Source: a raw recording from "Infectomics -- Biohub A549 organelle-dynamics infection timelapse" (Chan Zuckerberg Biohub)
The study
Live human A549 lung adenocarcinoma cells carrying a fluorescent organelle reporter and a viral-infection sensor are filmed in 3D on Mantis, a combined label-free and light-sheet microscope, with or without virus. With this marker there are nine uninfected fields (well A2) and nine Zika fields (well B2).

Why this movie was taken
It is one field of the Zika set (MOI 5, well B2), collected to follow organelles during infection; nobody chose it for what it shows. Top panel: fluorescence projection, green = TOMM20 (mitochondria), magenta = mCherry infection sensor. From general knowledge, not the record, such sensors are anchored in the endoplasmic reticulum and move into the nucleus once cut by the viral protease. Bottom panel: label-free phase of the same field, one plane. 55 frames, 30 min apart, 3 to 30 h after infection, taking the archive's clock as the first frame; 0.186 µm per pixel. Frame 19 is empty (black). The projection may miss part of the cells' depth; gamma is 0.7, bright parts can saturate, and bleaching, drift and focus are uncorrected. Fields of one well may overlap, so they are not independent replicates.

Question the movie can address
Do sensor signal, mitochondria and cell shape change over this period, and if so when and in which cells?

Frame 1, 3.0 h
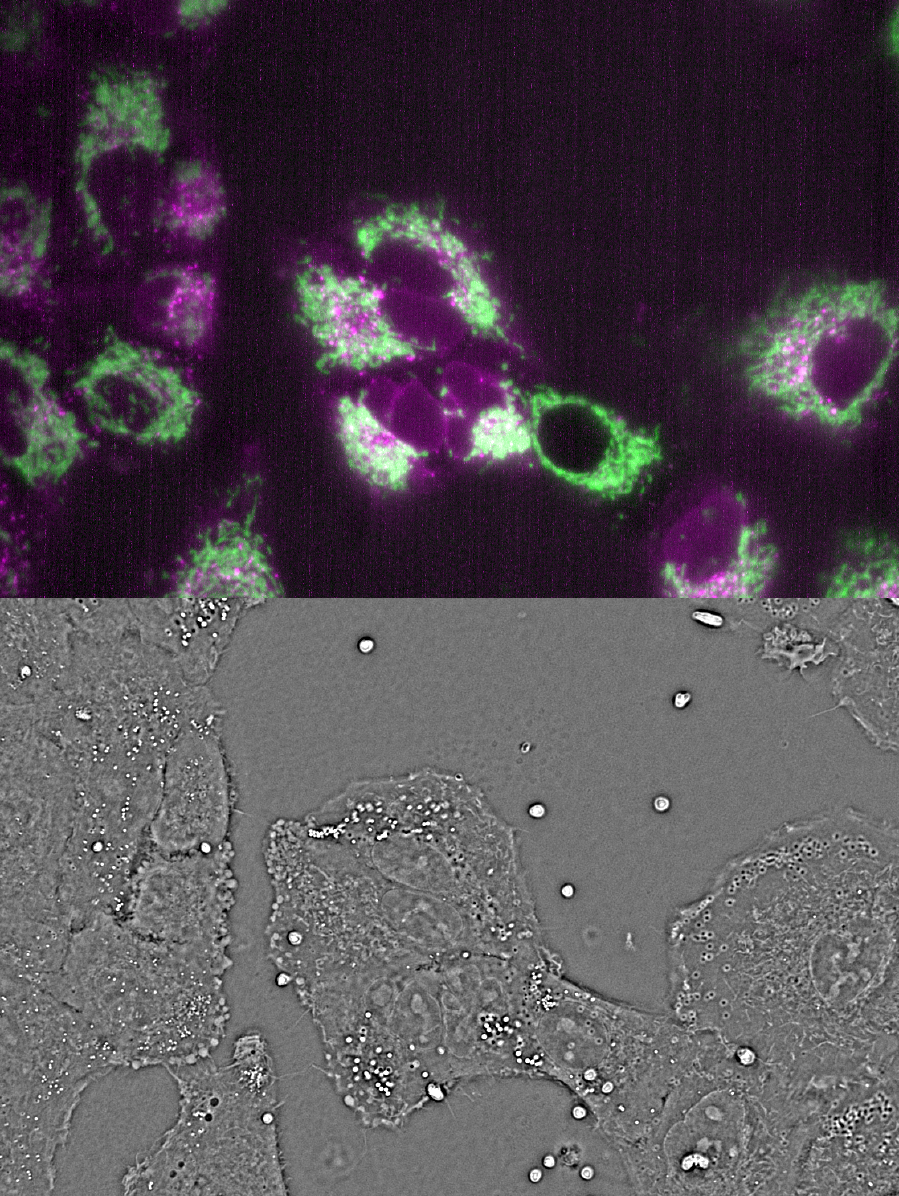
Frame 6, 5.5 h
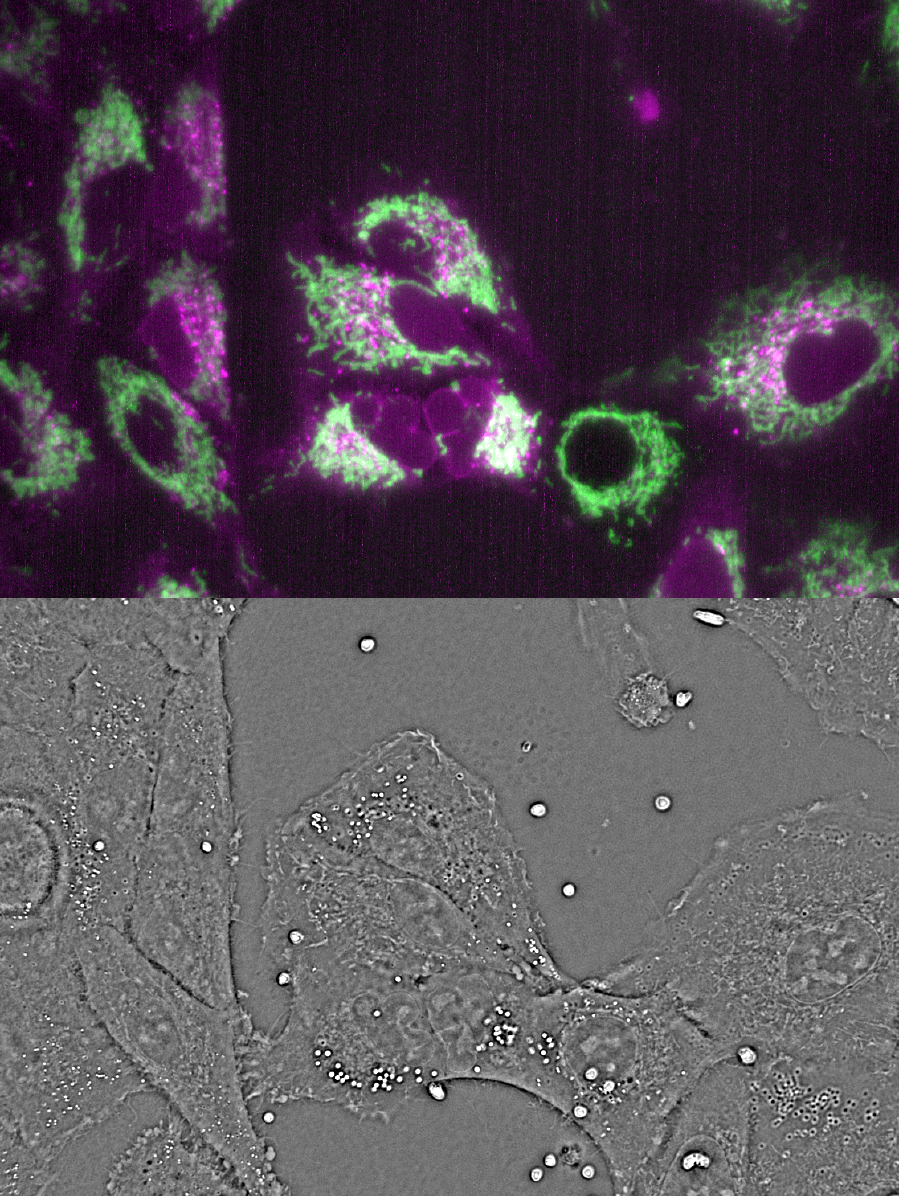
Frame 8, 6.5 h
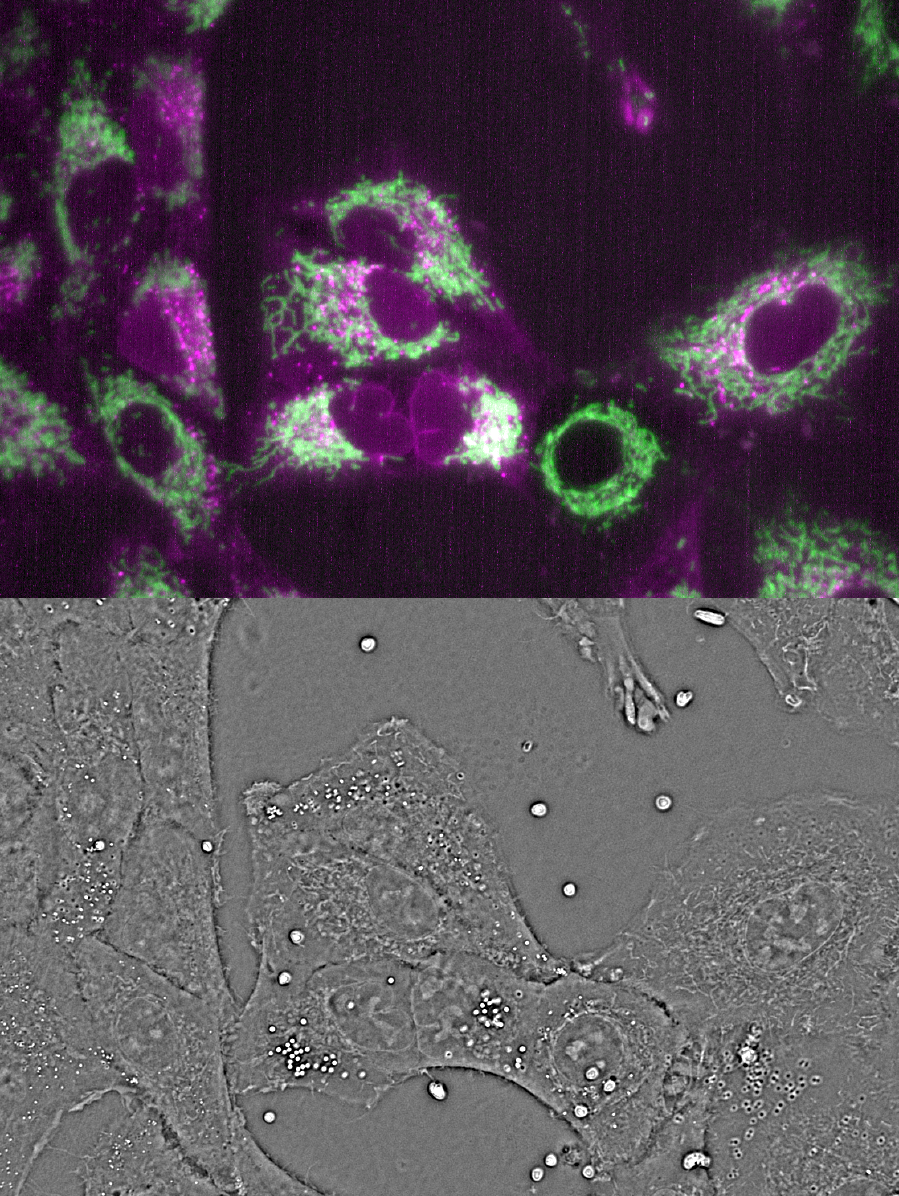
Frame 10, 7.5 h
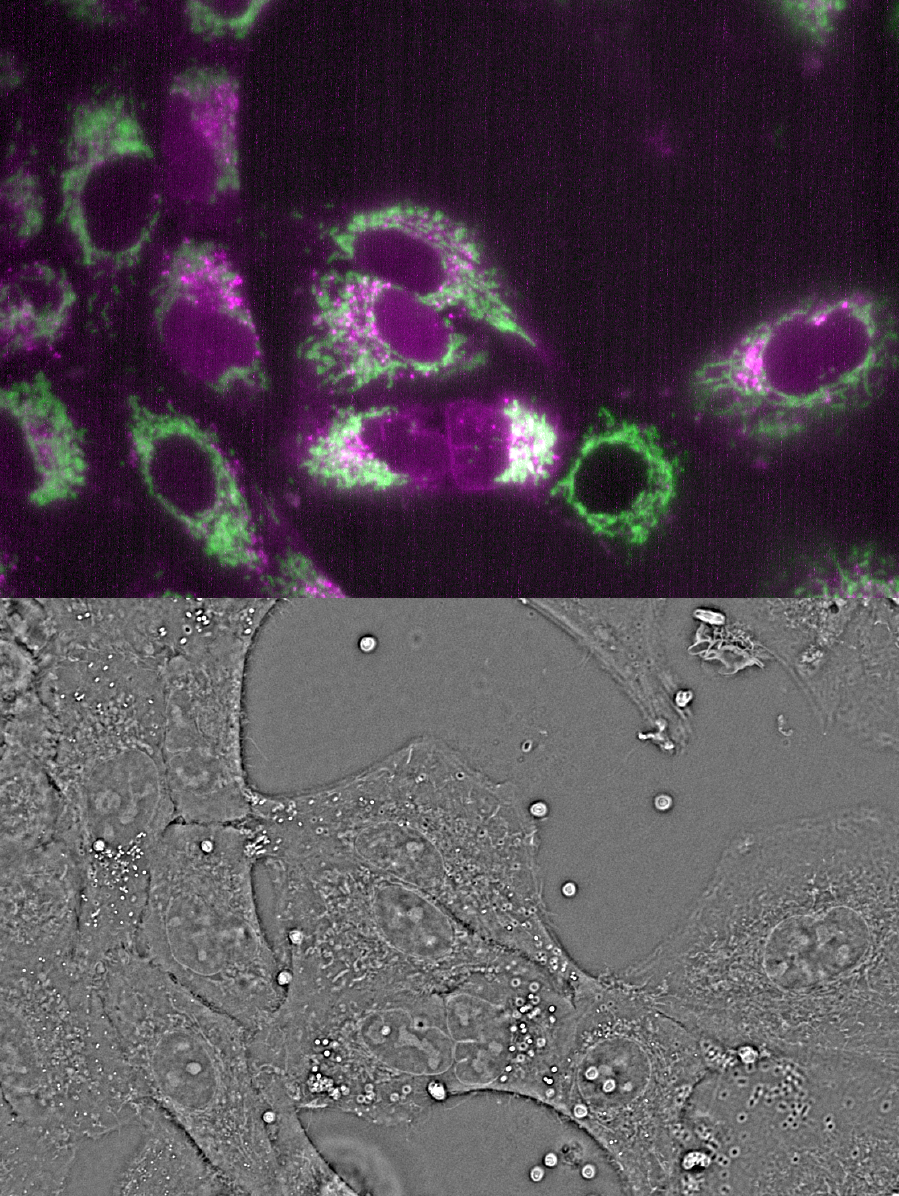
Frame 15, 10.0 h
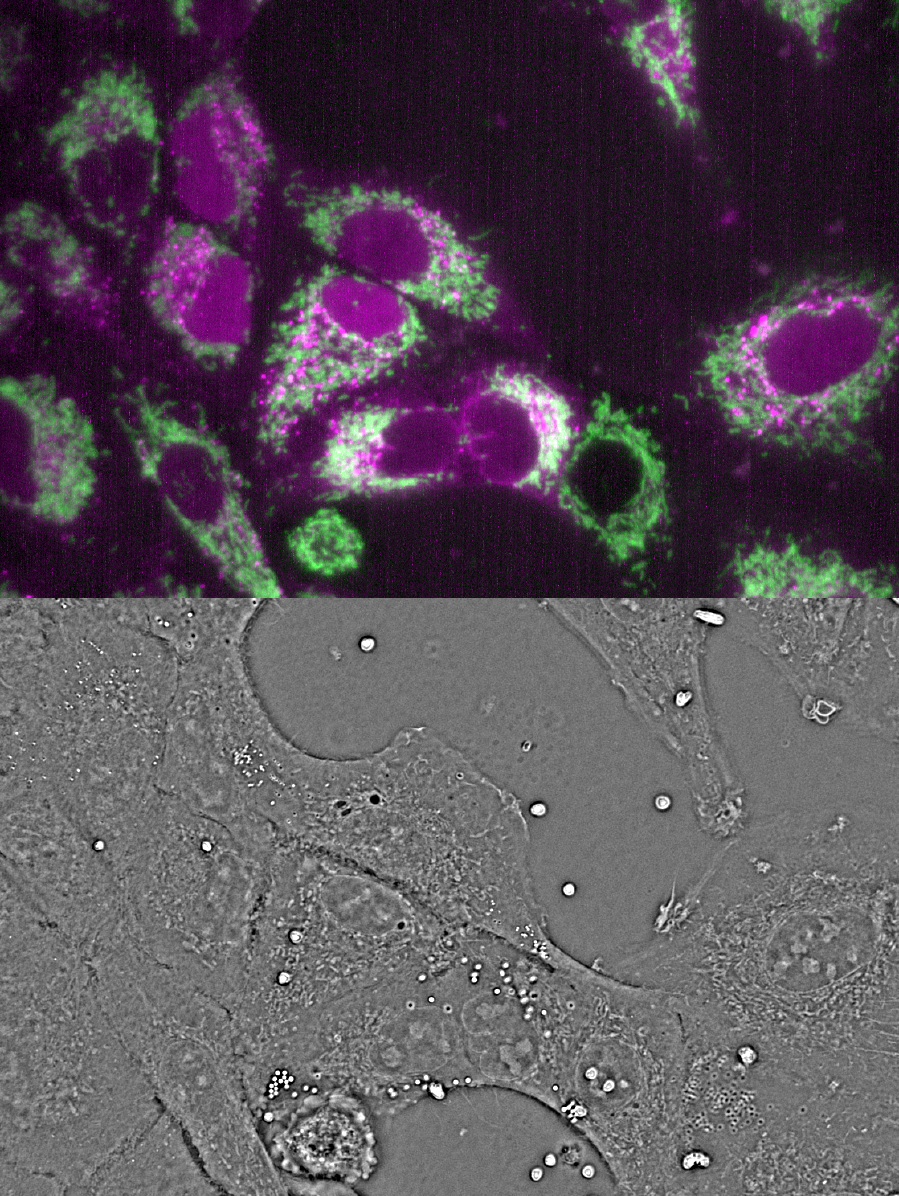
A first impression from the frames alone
A pair, and later its daughters, keep sensor out of their nuclei among responding neighbours. Seen: the two cells have some of the strongest sensor in the field and touch responders, yet their nuclei stay dim to 30 h, apart from a small late rise in the daughters. Their facing nuclei and initially lobed envelopes suggest that they are sisters. Inference: if so, the shared non-response may be an inherited state, such as low receptor or entry capacity, an antiviral state, or a cell-cycle stage at inoculation. The large cell's daughters share the opposite fate. Strong sensor expression makes poor reporting less likely than in the low expressor. At MOI 5 few cells should escape by chance if infection is random and the titre applies to these cells, so two adjacent escapes deserve explanation.

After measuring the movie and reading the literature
Two neighbouring cells stay sensor-negative during Zika exposure
Two touching, probably sister, lung cells and the two daughters of one of them showed no clear sign of infection on a protease sensor while most neighbours did, but 10 of 42 sampled cells elsewhere in the same Zika well look alike, and whether sisters share this more than other neighbours was not tested.

Untested first: no viral RNA or protein was stained, sister and equally close non-sister onsets were not compared, and the fields come from one well. The cause of the dim nuclei is therefore unknown.

A sensor of this kind sits on the endoplasmic reticulum and enters the nucleus when the viral protease cuts it (general knowledge; a comparable sensor is in PMC9640912).

What is seen: 2 of 2 touching cells with strong cytoplasmic sensor keep dim nuclei, 128-247 over f1-38, and the right one is still about 165 at 30 h. An adjacent cell rises from 169 to 656 by 21.5 h. The left cell divides at 26.5 h and both daughters read 182-282. Thirty-five uninfected readings span 18-242. Four readings of these cells exceed 242 slightly, and both daughters' final nucleus/perinuclear ratios (0.44, 0.48) sit just above the uninfected maximum of 0.43. A slight late rise is possible, though it is not steady. Projection should add overlying ER to a nuclear reading, so it cannot readily explain dim nuclei, but it could produce that small excess.

That the pair are sisters is inferred from facing lobed nuclei, organelles at opposite ends and a border appearing only at about 11-13 h. One cell with two nuclei that later separates is not excluded.

The pair is not unique. By eye, 13 of 55 sampled sensor-expressing nuclei in four Zika movies are dim at 30 h, 10 of 42 outside this movie. The classes overlap: three called responders also read in the uninfected range.

Inheritance is undecided. Daughters ended in the same class in 7 of 7 filmed Zika divisions followed, which taken alone supports it. But 4 of 7 followed late divisions of mothers whose state was already evident. The 3 early ones all ended responding, the common fate, so no shared non-response was seen to arise. One of those 3, in B_2_001002, had daughters turning on at about 16 and 24 h. A dark nucleus at 22 h can thus be a late responder, and the film may stop too soon for this pair.

Cell-cycle stage is a weak rival: a similar touching pair in B_2_002001 responded, and PMC5826272 saw no clear cell-cycle effect for dengue. That paper also recovered no virus-free cells late, which counts against simple escape. An uncleavable sensor in this clone remains open.

Best reading: known infection heterogeneity or delay, falling on two neighbouring, probably sister, cells. What is left as new is this single example; a sister tendency in these cells remains a hypothesis.

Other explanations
1. Inherited low permissiveness or antiviral state: about 20%. For: 7 of 7 filmed Zika divisions whose daughters were followed ended in the same class (main 2, B_2_002001 3, B_2_001002 2; identities by eye, one pair not measured). A touching, unfilmed pair in B_2_002001 also rose together, 257/276 at f16 to 621/591 at f38. Why this is weak: in 4 of 7 the mother's state was already evident at a late division (3 dim, 1 responding), and only 3 of 7 divided early, before responding. Those 3 all ended responding, the majority fate, so no independently acquired shared non-response was filmed. Against: 1 of those 3 had an onset gap of about 7-9.5 h; onset gaps in the other two were not measured.
2. Sensor not cleaved or not imported in this clone: about 12%. Untested. For: strong cytoplasmic sensor. Against: neighbours report well.
3. Cell-cycle stage at inoculation: about 5%. For: the pair looks post-mitotic at 3 h. Against: a similar rounded touching pair in B_2_002001 responded (n=1); PMC5826272 saw no clear cell-cycle effect for dengue.
4. Projection, display, focus or bleaching: about 3%. A projection adds ER above and below the nucleus, so it should raise rather than lower nuclear readings; the nuclear outlines stay visible and neighbours brighten in the same frames. It could create or hide the small late rise in the daughters.

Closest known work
Nearest opened: PMC5826272 (passages), single-cell viral RNA in Huh7 with dengue (MOI 1, 10) and Zika (MOI 1): extreme heterogeneity, virus-free bystanders at 4 and 12 h, none recovered late, no clear cell-cycle effect. Same heterogeneity; it has no lineage and no live onset. Left as new here: only this example of a touching, probably sister, pair dim to about 30 h, plus one filmed sister pair about 8 h apart.
PMC9640912 (opened in passages): ER-anchored flavivirus protease sensor in U2OS, dengue MOI 10, nuclear onset about 8 h, half-maximum about 14 h, cells traced singly. Same kind of sensor; no sister comparison in the passages read.
PMC5676043 (not opened, abstract only): HSV-1 tracking, host-cell state predicts successful infection.
PMC11347022 (not opened, abstract only): vaccinia onset timing depends on MOI.
PMC6039982 (not opened, abstract only): A549 pedigrees under a toxin correlate.
Limited searches found no direct report on flavivirus sister concordance.

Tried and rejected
Late rise in daughters as onset: not accepted, not excluded (non-monotonic; two readings and both final ratios just above the uninfected maximum). Division as a sign of no infection: rejected, a responding cell also divides. Strict sister synchrony: contradicted by one filmed pair. Not scored: a B_2_002001 pair whose one cell left the field after about f37, both dim until then (99 and 116), and low-expressing cells, which cannot report. Discarded as misplaced: second-cell positions at f1 and f10 for the touching pair in a check. Not run: sister versus non-sister statistics, blinded census, field-overlap check; no tool calls remained.

